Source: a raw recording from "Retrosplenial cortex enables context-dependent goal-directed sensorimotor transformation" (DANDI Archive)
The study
Thirsty head-fixed mice learn to lick for water within 1 s of a 3 ms whisker deflection, but only in one of two background noises, which alternate every 20 trials. Licking after a 10 ms tone is always rewarded. The authors ask how context changes the flow of cortical activity from sensation to movement.

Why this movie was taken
It is one of many control sessions with a calcium-insensitive marker, here GFP (line inferred), in awake mouse PB200. Brightness changes reflect blood, movement or stray light, not calcium. One panel shows dF/F of the left dorsal cortex through the cleared skull: anterior right, lateral up, midline along the bottom. The top right corner is outside the brain and can flicker. Grey runs from -3.2% (black) to +2.8% (white), relative to each pixel's 25th percentile. Frames average 15 raw frames (0.15 s each), covering 0 to 29.85 s; pixels are 27.8 µm. There is light smoothing, no haemodynamic correction, and single cells are not resolved. Events: 2.9 s whisker deflection in brown noise (rewarded context); 11.9 s no-stimulus trial in pink noise (unrewarded); 22.7 s no-stimulus trial. No lick response was recorded; other movements are not listed.

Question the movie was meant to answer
Without a calcium signal, does brightness change across the cortex, where and when, and does it relate to the trial events?

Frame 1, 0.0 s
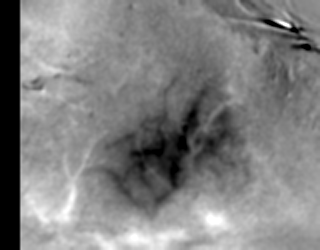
The filmed system is the left dorsal cortex of an awake mouse and the blood supply that feeds it. Neurons and glia here carry GFP, whose emission does not follow calcium, while pial arteries, penetrating arterioles, capillaries and veins run over and through the tissue. Haemoglobin absorbs both the exciting light and GFP's emission, so added blood darkens the cortex and lost blood brightens it. In other work, local neural activity and arousal or movement dilate arterioles within about a second, and blood volume peaks and recovers over several seconds. The session asks how much this vascular signal, plus movement, could imitate a calcium response around a whisker deflection and two no-stimulus trials.

The cortex is already unevenly perfused, 2.9 s before the deflection. A central territory, probably limb and neighbouring sensorimotor cortex, is well below its reference, and its darkest parts form branching, vessel-shaped segments within a diffuse dark halo. That pattern fits dilated surface arteries with a fuller capillary bed, perhaps after earlier movement. By contrast, a forked vessel in posterior medial cortex, probably a draining vein, and patches along the midline are bright, suggesting less absorption there, although vessel displacement could contribute. The scheduled stimulus cannot have caused this state.

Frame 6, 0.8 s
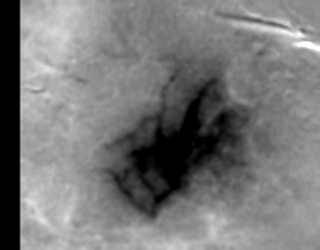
The central sensorimotor territory is still gaining blood, so the dilation behind it was under way rather than finished when the movie began. GFP fluorescence falls by about 0.8% within 0.3 s and then more slowly: the separate dark vessel segments merge into a core at or below the display's floor, and thin branches running laterally and toward the midline become sharper. This deepening in a fixed, branching pattern fits surface arteries widening while the capillary bed around them fills, probably after earlier local activity or movement. Tissue displacement alone would explain it less well.

The posterior medial vessel and midline patches behave differently. They lose most of their brightness by 0.3 s, and the forked vessel faintly returns at 0.6 s. In other work, large veins draining to the midline sinus lose blood at the onset of locomotion, before the cortex fills (PMC11931294), so these may be veins that emptied during a movement just before the movie. The speed and partial reversal also fit brain movement or a pressure pulse. The deflection is still 2.1 s away, so this large calcium-independent drop is not stimulus-evoked.

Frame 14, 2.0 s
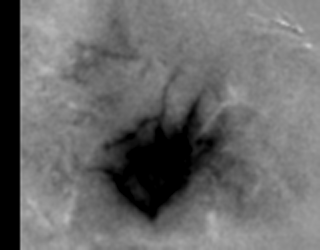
Extra blood now spreads across posterior cortex while part of the sensorimotor territory clears. From about 0.9 s, the anterior-lateral arm of that territory regains fluorescence, consistent with arterioles there narrowing and capillaries emptying. The posterior-medial part holds, then darkens quickly between 1.5 and 1.8 s, until the tissue between its vessels merges with a core at the display floor. The vessels stay in place while the balance changes, which favours local differences in dilation over sideways brain movement.

From 1.5 s, barrel, auditory and probable visual cortex darken together, by roughly 1 to 1.5% in half a second, and a patch with vessel-like branches stands out near secondary whisker cortex. So broad a fall fits a widespread rise in blood volume, as body movement produces in other work (PMC8802326), though altered light could add. A thin bright line, probably a vein, stands out along the recovering anterior border.

No behaviour is listed, so movement or arousal is only a probable cause. Barrel cortex is already falling 0.9 s before the deflection, so any later response will start from a moving baseline.

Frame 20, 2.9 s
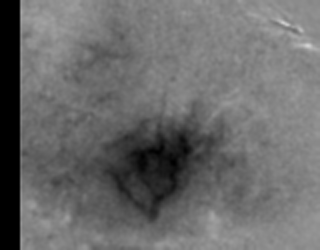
The sensorimotor territory is now losing its extra blood, and this begins well before the deflection at 2.9 s. The core stays at the display floor until about 2.3 s, then GFP fluorescence recovers quickly. The fine lateral branches fade first, the core shrinks from its edges, and by 2.7 to 2.9 s tissue between the vessels is brighter than the vessels themselves. This order suggests that small branches narrow and capillaries empty while larger surface vessels stay wide. In another GFP session of this mouse, the same network darkens as sharp branches before the diffuse core does, while veins draining to the midline stay bright, which supports calling it arterial.

Barrel cortex reaches its lowest level, about 1.3% below reference, near 2.2 s and then brightens, so it too is losing blood before the whisker moves. The branched patch beside it eases more slowly. Posterior medial and probable visual cortex darken until about 2.4 s and then stay dark.

Because clearing blood brightens the cortex, this rebound could pass for a rising calcium response if it continues after the deflection. Nothing so far can be attributed to the whisker stimulus.

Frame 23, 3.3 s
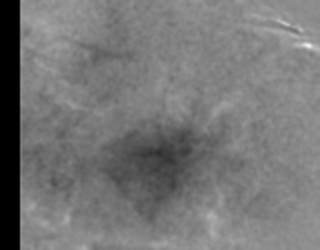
Blood keeps draining from sensorimotor and whisker cortex through the deflection, continuing recoveries that started about 0.7 s earlier. In the sensorimotor territory GFP fluorescence rises throughout, and by 3.3 s only a moderate, diffuse darkening remains. The order has changed: the vessels converging toward the midline were the darkest structures at 2.9 s, but they now lose contrast faster than the tissue between them and have almost merged with it. Such quick fading fits surface arteries narrowing while blood lingers in capillaries and venules. No paired vessel edges appear, so brain displacement is an unlikely cause.

Barrel cortex brightens by about 0.4% between 2.9 and 3.3 s, the same pace as just before the deflection. In a GCaMP mouse from the same study, the signal there jumps by more than 1% within one 0.15 s step after a deflection; no such step appears here. A stimulus-driven dilation would darken the cortex and usually takes longer to build, so this brightening is better explained by the earlier vascular event. Its timing could nevertheless mimic a calcium response in both whisker and sensorimotor cortex.

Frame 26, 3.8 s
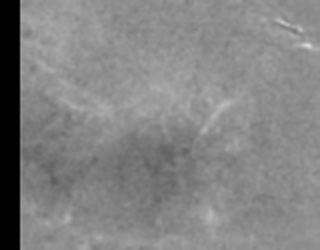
The sensorimotor territory has nearly cleared its extra blood, and its surface vessels now seem to be narrowing ahead of the tissue around them. GFP fluorescence rises most between 3.3 and 3.5 s, then more gently, leaving a faint, diffuse deficit that probably reflects blood still in capillaries and venules. Meanwhile the vessel along the anterior border sharpens into a continuous bright line, and fainter bright lines appear along the lateral edge of the former core. No dark edge runs beside the main line, so low blood content explains it better than displacement. In another GFP session of this mouse, the same vessel joins a tree converging on the midline and brightens along with the posterior fork, so it is probably a vein that has not yet refilled.

Posterior lateral cortex loses its last dark, vessel-like streak. Barrel cortex has risen more than 1% since the deflection and now lies above its reference, while posterior medial cortex lags, still about 0.5% below reference but brightening. At 0.9 s after the deflection, no focal darkening marks a whisker-evoked dilation. The broad brightening continues the earlier recovery, so a stimulus contribution cannot be separated, yet its size in barrel cortex would suit a calcium response.

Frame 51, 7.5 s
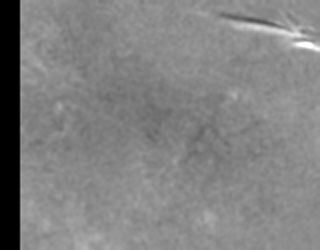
The sensorimotor territory finishes clearing its extra blood, then a new, weaker filling begins beside it. The remaining GFP deficit vanishes between 3.8 and 4.3 s, and this tissue stays near its reference for about 2 s. Barrel cortex overshoots to about 0.5% near 3.9 s and is back at reference by 4.8 s. The anterior border vessel remains active: its bright line fades by 5.0 s, returns at 5.7 to 6.3 s with a forked extension toward the midline, and is lost by about 7 s. That connection fits a vein whose blood content varies. From about 7.0 s a dark streak appears beside its medial end, not on it, and is probably a small artery widening. By 7.5 s a diffuse darkening spreads laterally and posteriorly into barrel cortex, suggesting renewed dilation there.

Probable visual cortex keeps its own timing: it nearly recovers by 4.5 s, darkens again until about 6.0 s, then returns to reference.

No focal darkening marks barrel cortex in the first 3 s after the deflection. The new filling starts about 4 s after it, so spontaneous arousal or movement is a likelier cause, though neither was measured.

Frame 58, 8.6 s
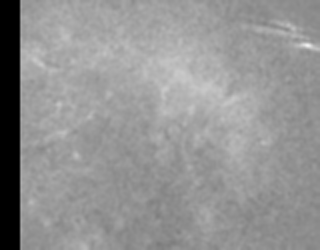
The new filling is brief and centred lateral to the former core, between orofacial and barrel cortex: it deepens until about 8.0 s, when barrel cortex lies 0.7% below reference, then reverses. By 8.6 s the anterior-lateral tissue holds less blood than at its reference. GFP fluorescence rises there first from 8.1 s, then more posteriorly, as a broad band with few sharp vessels. This fits narrowing arterioles and emptying capillaries, and repeats the earlier anterior lead. Cortex near the midline darkens slightly until 8.4 s, again on separate timing.

The brain itself probably shifts around 7.7 to 7.8 s. Fine vessels across distant regions, including a posterior medial fork, gain adjacent dark and bright edges, and a posterior spot splits the same way; nearly all this is gone by 8.1 s. Simple dilation should not produce such pairs, so the mouse probably moved. The darkening began before that, from about 7 s, so displacement alone cannot explain it.

The brightening comes over 5 s after the deflection and 3 s before the next trial, so it looks spontaneous, perhaps linked to an unrecorded body movement.

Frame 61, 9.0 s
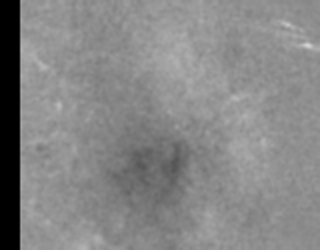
The posterior-medial part of the sensorimotor territory is filling with blood again, close to where the core lay in the first seconds. GFP fluorescence dips diffusely there at 8.7 s, and two darker foci stand out by 8.9 s. By 9.0 s the more anterior focus has sharpened into a streak running mediolaterally, probably a surface artery widening while nearby capillaries fill. The streak has no bright partner edge, the surrounding darkening is broad, and the dark vessels partly match those of the first seconds, so dilation of the same arteries explains this better than the brain shift near 7.7 s.

Lateral and posterior cortex also darken mildly, and the anterior-lateral tissue loses much of its brightness as blood returns toward its reference level. The filling has therefore moved from lateral to posterior-medial cortex rather than ended at 8.6 s.

This onset comes nearly 6 s after the deflection and about 3 s before the next trial, but only about 1 s after the probable brain shift. Brief body movements drive such blood-volume rises in somatosensory cortex in other work (PMC8802326), so that movement is a good candidate, with arousal or vasomotion as alternatives.

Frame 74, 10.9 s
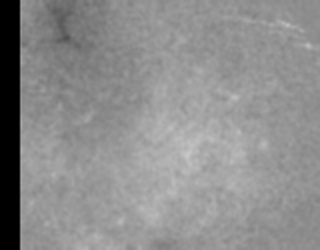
The sensorimotor territory completes this filling quickly, then empties past its reference, while blood builds up in far posterior lateral cortex. By 9.3 s the mediolateral streak and its neighbour merge into a broader dark core, as if the capillary bed had filled around the widened vessels. GFP fluorescence then recovers from the anterior side first, leaving one small posterior focus at 9.9 s. The core is gone by 10.4 s, and a broad, vessel-poor brightening replaces it by 10.9 s, consistent with arterioles narrowing and capillaries emptying. The anterior lead seen earlier therefore repeats.

Lateral posterior cortex darkens diffusely at 9.3 s, eases by 9.9 s, then darkens again from 10.4 s. A branched vessel sharpens within that halo by 10.7 s and persists without a clear bright partner edge, so local dilation, probably arterial, explains it better than displacement. The next trial, without a stimulus, starts 1 s later, so this pattern is spontaneous or movement-related and will carry into its baseline.

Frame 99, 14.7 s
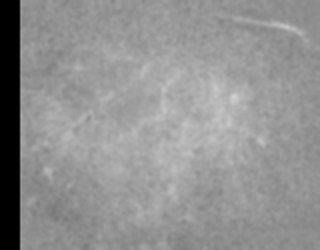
Blood volume in the sensorimotor territory swings across the no-stimulus trial at 11.9 s, and a probable body movement falls inside it. Blood returns to anterior-lateral tissue first, so by 12.2 s the raised GFP fluorescence is confined to the posterior-medial part, where it peaks near 1.4% at 12.5 s. At that moment the brain probably shifts: a posterior spot splits into dark and bright edges, and thin vessel lines flash across posterior, medial and midline cortex, much as at 7.7 to 7.8 s. Signal drops in one step at 12.6 s.

Tissue from barrel to orofacial cortex then brightens to nearly 1% at 13.2 s, before the territory refills. Fine dark segments appear posterior-medially by 13.5 s, and the whole territory is mildly darker at 14.1 s, a shallow filling 1 to 2 s after the shift. By 14.7 s it brightens again, with thin, branching bright lines in its lateral part, most without a dark partner edge; these are probably surface vessels carrying less blood.

The posterior lateral vessel and its halo fade by 12.2 s, so that dilation was brief too. No sensory stimulus was given, so movement explains these swings better. Because it came about 0.5 s after trial onset, its artefact and the later filling could both enter a trial-aligned average.

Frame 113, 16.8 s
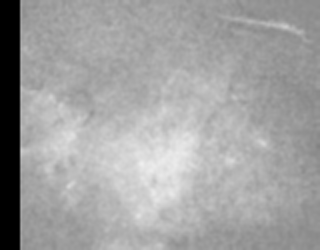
The posterior-medial sensorimotor territory empties of blood while its anterior neighbour refills, so the low-volume phase again passes from anterior to posterior. GFP fluorescence rises posterior-medially by 15.0 s, while anterior-lateral tissue loses its brightness by 15.5 s and most of the thin bright lines fade, as if those vessels were refilling. The posterior-medial rise then holds until a quick step between 16.5 and 16.8 s takes it to roughly 2% above reference. Tissue elsewhere brightens slightly in that step, so movement or light may add to it.

A dark vessel appears along the emptied area's anterior margin at 15.8 s, sharpens through 16.1 to 16.5 s, then fades. It follows the course of the border vessel that was bright near 3.8 and 6 s, so it is probably the same vein, now holding more blood than the emptied tissue beside it. A far posterior patch, probably visual cortex, also brightens up to a sharp edge, suggesting a separately controlled vascular territory.

No sensory stimulus was given, so this calcium-like rise reflects spontaneous vasomotion, arousal or movement.

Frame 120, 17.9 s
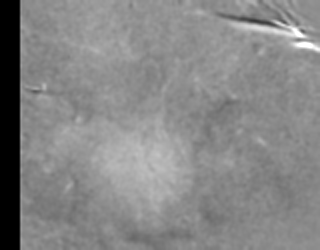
The mouse's brain probably shifts under the window as blood returns to posterior cortex. The posterior-medial low-blood area keeps its high GFP fluorescence until about 17.3 s, then dims, consistent with arterioles relaxing and capillaries refilling. The probable visual patch loses its sharp outline between 17.1 and 17.4 s, ahead of its neighbour, which fits separate vascular control.

By 17.9 s a pair of dark and bright edges appears at the posterior margin, and almost the whole cortex darkens in one 0.15 s step. Bright midline patches turn into a dark streak. A change this fast and widespread suggests body movement or altered light more than blood filling, and the same posterior edges appeared in the shift at 12.5 s. Within it, a dark branch with a diffuse halo emerges in anterior sensorimotor cortex. The branch follows the border vessel, probably a vein; the halo may be early filling, though one frame cannot establish that. The next trial is nearly 5 s away, so no trial event explains this calcium-independent drop.

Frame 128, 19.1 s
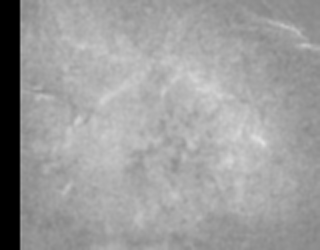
Blood fills the anterior-lateral sensorimotor territory briefly, then leaves as the fuller phase moves posterior-medially. A diffuse, vessel-streaked halo forms lateral and posterior to the dark border vessel by 18.3 s, which supports the early filling I suggested at 17.9 s. The border vessel stays in place and remains sharp through 18.5 s; it is probably a vein alongside the filling tissue. A thin bright line across the posterior-medial low-blood area and streaks near the midline appear only around 18.0 s, as at 12.5 s, so those probably belong to the same brain shift.

From 18.6 s the anterior side empties first. By 19.1 s its dark branch is nearly gone and bright vessel lines border the territory laterally, consistent with narrowing vessels. The posterior-medial area meanwhile loses its high GFP fluorescence and turns mottled with fine dark segments, as if refilling, so the anterior lead repeats.

Most of the cortex brightens between 18.6 and 19.1 s while the edges weaken, so the brain settling back may contribute. The filling follows the shift within about half a second, with the next trial over 3 s away, so movement is the likelier trigger.

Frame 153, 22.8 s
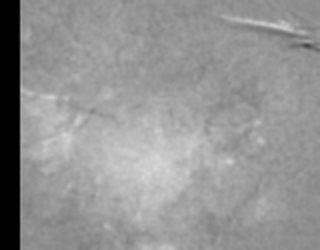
The sensorimotor territory repeats its anterior-to-posterior sequence of emptying and refilling, and is still in it when the no-stimulus trial begins at 22.7 s. Posterior-medial tissue is fullest near 19.5 s, about 1.5 s after the brain shift, with dark vessels partly matching those of the first seconds. By 20.3 s GFP fluorescence is high across most of the territory, consistent with widespread arteriolar narrowing. Blood returns anterior-laterally first: the curved border vessel stands out dark there at 21.0 s, and a diffuse dark halo surrounds it by 21.6 s, while posterior-medial tissue stays bright up to a well-defined border. By 22.8 s the anterior filling has eased. Probable visual cortex brightens again from 21.0 s beside a vessel, supporting a separately controlled territory.

Anterior fillings near 15.5, 18.3 and 21.6 s recur faster than classical 0.1 Hz vasomotion, perhaps because of repeated arousal or movement. The last follows a flicker outside the brain near 21.2 s, a hint of movement, but no brain shift is visible. No abrupt change follows trial onset, though only 0.1 s has passed.

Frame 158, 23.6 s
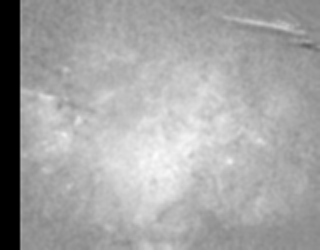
The sensorimotor territory empties of blood as a whole, just after the no-stimulus trial starts. GFP fluorescence was already high posterior-medially and keeps climbing there, while the anterior dark halo fades by 23.1 s. Raised signal then spreads anterior-laterally, by about 1.3% within 1 s of trial onset over orofacial cortex, so by 23.6 s one bright band spans both parts. Narrowing arterioles and emptying capillaries explain this diffuse, vessel-poor rise well. Cortex beyond the territory brightens slightly too, so movement or light may add to it, though no paired edges betray a brain shift.

The last anterior filling did not pass posterior-medially, so the anterior-to-posterior sequence I described is not obligatory. A curved dark vessel segment emerges at the medial border by 23.6 s, perhaps an artery that stays wide, or simply one exposed by brighter surroundings.

No sensory input was given, and the anterior signal was already rising from about 22 s, before the trial. Low-volume phases near 16.8, 20.3 and now 23.6 s show that such rises recur without a stimulus, though one trial cannot exclude a link. Aligned to trial onset, this rise would resemble a calcium response.

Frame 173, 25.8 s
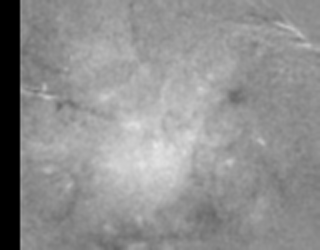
Blood returns partly to the sensorimotor territory from its anterior side, so the usual order resumes after the shared low-volume phase. GFP fluorescence falls by about 1% anterior-laterally from 23.9 to 24.9 s, while posterior-medial tissue dims less and remains the brightest area at 25.8 s. Probable visual cortex dims too. The refilling then stalls: anterior-lateral signal climbs again until 25.7 s as the whole cortex brightens, before almost all of it darkens in one 0.15 s step.

At the anterior border, a thin dark streak appears by 24.6 s and thickens into a small focus with a tail at 25.1 s. It eases at 25.5 s, then darkens as a compact spot without a bright partner edge. It lies at the lateral end of the border vessel, and its tail follows that vessel, so the same vein is probably gaining blood; a neighbouring artery cannot be excluded.

The brain probably shifts between 25.7 and 25.8 s, when bright midline patches give way to dark streaks and posterior vessel edges sharpen, much as at 12.5 and 17.9 s. The medial curved vessel fades by 24.3 s, so it was not an artery that stayed wide.

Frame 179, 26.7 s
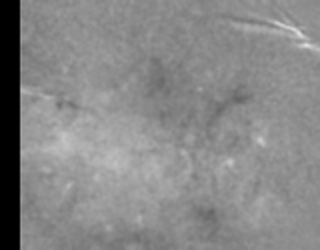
Blood is now refilling the sensorimotor territory, and the filling passes from its anterior border toward its posterior-medial part. The compact anterior spot gains a diffuse extension from 26.1 to 26.3 s, which resolves by 26.7 s into a curved branch running posteriorly and medially. The branch retraces the border vessel, so a refilled vein is more likely than a newly widened artery, and the diffuse extension is probably capillary blood that is already easing. A second, broader dark patch develops lateral and posterior to it from 26.3 s, perhaps fed by an arteriole. Posterior-medial tissue holds its high GFP fluorescence until about 26.1 s, then dims steadily, leaving only faint residual brightness toward the posterior side.

A thin bright line crosses the posterior-medial area mainly at 25.9 s and is gone by 26.3 s, as near 12.5 and 18.0 s. The brain shift therefore recurs with much the same pattern, probably because the mouse makes a similar movement, and again a filling follows within about half a second. In other work, brief twitches raise blood volume in somatosensory cortex (PMC8802326), so movement may trigger this filling, though none was recorded.

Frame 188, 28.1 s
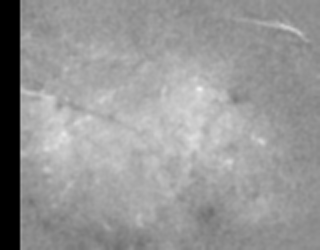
The sensorimotor territory's blood-rich phase moves posterior-medially as its anterior side empties. By 27.0 s the anterior branch shrinks to a spot and the lateral patch nearly disappears, while a branching dark network emerges posterior-medially and strengthens through 27.3 s. Its vessels keep their places, have no consistent bright partner edges and partly match the network of the first seconds, which fits the same arteries widening around fuller capillaries. The filling peaks about 1.4 s after the brain shift, much as the posterior-medial fillings near 9.3 and 19.5 s followed theirs.

The network weakens by 27.6 s and is almost gone by 27.9 s, so emptying follows from the anterior side too. At 28.1 s GFP fluorescence is high across most of the territory, with a thin bright line that is probably a vessel carrying less blood. The anterior border spot persists while arteries and capillaries empty around it, as a slower vein might.

Probable visual cortex also brightens again beside a dark vessel. Alternating brightness steps across much of the cortex suggest that movement or light adds to this late rise, which comes over 5 s after the no-stimulus trial began.

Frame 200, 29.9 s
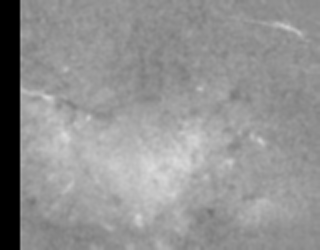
The sensorimotor territory empties to another low-volume phase, then refills from its lateral side. GFP fluorescence peaks across nearly the whole territory at 28.7 s, with thin bright lines laterally that suggest emptier surface vessels. It then falls by almost 2% over orofacial cortex by 29.6 s, while a medial band stays bright through 29.9 s. This filling runs more lateral-to-medial than the anterior-to-posterior order I described before, so its path varies. No brain shift precedes it, so not every filling needs a visible movement. In the last 0.3 s the lateral tissue has begun to brighten again.

The anterior border spot nearly vanishes at the peak and returns by 29.3 s, so brightness around it affects how dark it looks. A nearby anterior-medial dark streak also sharpens by 29.3 s, then eases, probably a brief vessel widening. Probable visual cortex dims again by 29.6 s.

The peak falls 6 s after the last trial began. The territory's swings recur before, between and after the events without consistent locking, so vascular tone and movement alone can produce percent-scale, regionally patterned, calcium-like changes in this recording; three trials cannot exclude a small evoked component.

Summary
Haemoglobin absorbs GFP's excitation and emission light, so this calcium-insensitive marker mainly reports cortical blood volume. Probable limb and orofacial sensorimotor cortex dominates. It starts full of blood (0.0 s) around dark, branching arteries, deepens, and begins clearing near 2.3 s, before the 2.9 s whisker deflection. Between 1.5 and 2.3 s nearly all posterior cortex, including barrel cortex, also darkens by 1.5 to 2%, then recovers. Narrowing arteries and emptying capillaries probably explain the clearing, nearly complete by 3.8 to 4.3 s.

Weaker fillings follow near 8.0 s (lateral), 9.3, 14.1, 18.3 to 19.5, 21.6, 26.4 to 27.3 and 29.6 s, separated by low-volume phases. Anterior tissue often leads posterior-medial tissue by about 1 s, but not always. Posterior and probable visual cortex keep partly separate timing.

The brain shifts briefly near 7.8, 12.5, 18.0 and 25.9 s, with a recurring pattern of vessel edges that suggests similar body movements. Posterior-medial filling is deepest about 1.4 to 1.7 s after each. Body movement therefore probably drives much of the blood signal, but none was measured, and the fillings at 21.6 and 29.6 s follow no visible shift.

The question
Largely answered for where and when; the relation to events remains partly open. Percent-scale, regional brightness changes occur without a calcium signal, strongest in sensorimotor cortex, before, between and after trials. In other work GFP also changes by about 1% at locomotion onset, near the size of calcium-indicator responses (PMC12119086). The most misleading change follows the deflection: barrel cortex rises by about 1.3% from 2.9 to 3.9 s. That rise began near 2.2 s, and it lacks the step within 0.15 s seen in a GCaMP mouse of this study, so it is rebound from an earlier filling. No focal darkening marks barrel cortex in the following 3 s. Around the no-stimulus trials, a brain shift falls about 0.5 s after the 11.9 s onset, and signal rises by about 1.3% over orofacial cortex within 1 s of the 22.7 s onset, having begun earlier. No consistent locking is visible. One deflection and two no-stimulus trials cannot exclude a small evoked component, and the shares of blood, movement and light remain unresolved.

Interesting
1. Four brain shifts are each followed by posterior-medial filling at a similar delay, and vessels partly matching the first seconds' network darken each time. In other work brief twitches raise blood volume in somatosensory cortex (PMC8802326), so fidgets could write a stereotyped false signal. I am fairly confident of the timing, less of the cause, with only four cases. Body video and pupil tracking would test it.

2. The anterior border vessel is bright for the first 6 s and dark along the same course from about 16 s. In another session of this mouse it joins a tree converging on the midline that brightens before the arteries darken. It is probably a vein that loses blood with movement and refills slowly; other work reports an early loss of blood from large draining veins at locomotion onset (PMC11931294). Confidence is moderate. Imaging labelled plasma and flow direction would settle it.

3. Probable visual cortex brightens up to a vessel-like border (16.8, 22.8 and 29.9 s). A separately controlled arterial territory could explain this; so could movement of the vessel, or a functional border. Confidence is low to moderate. Mapping visual areas and tracing arterial supply would distinguish these, while green-reflectance imaging would test whether blood volume changes there.

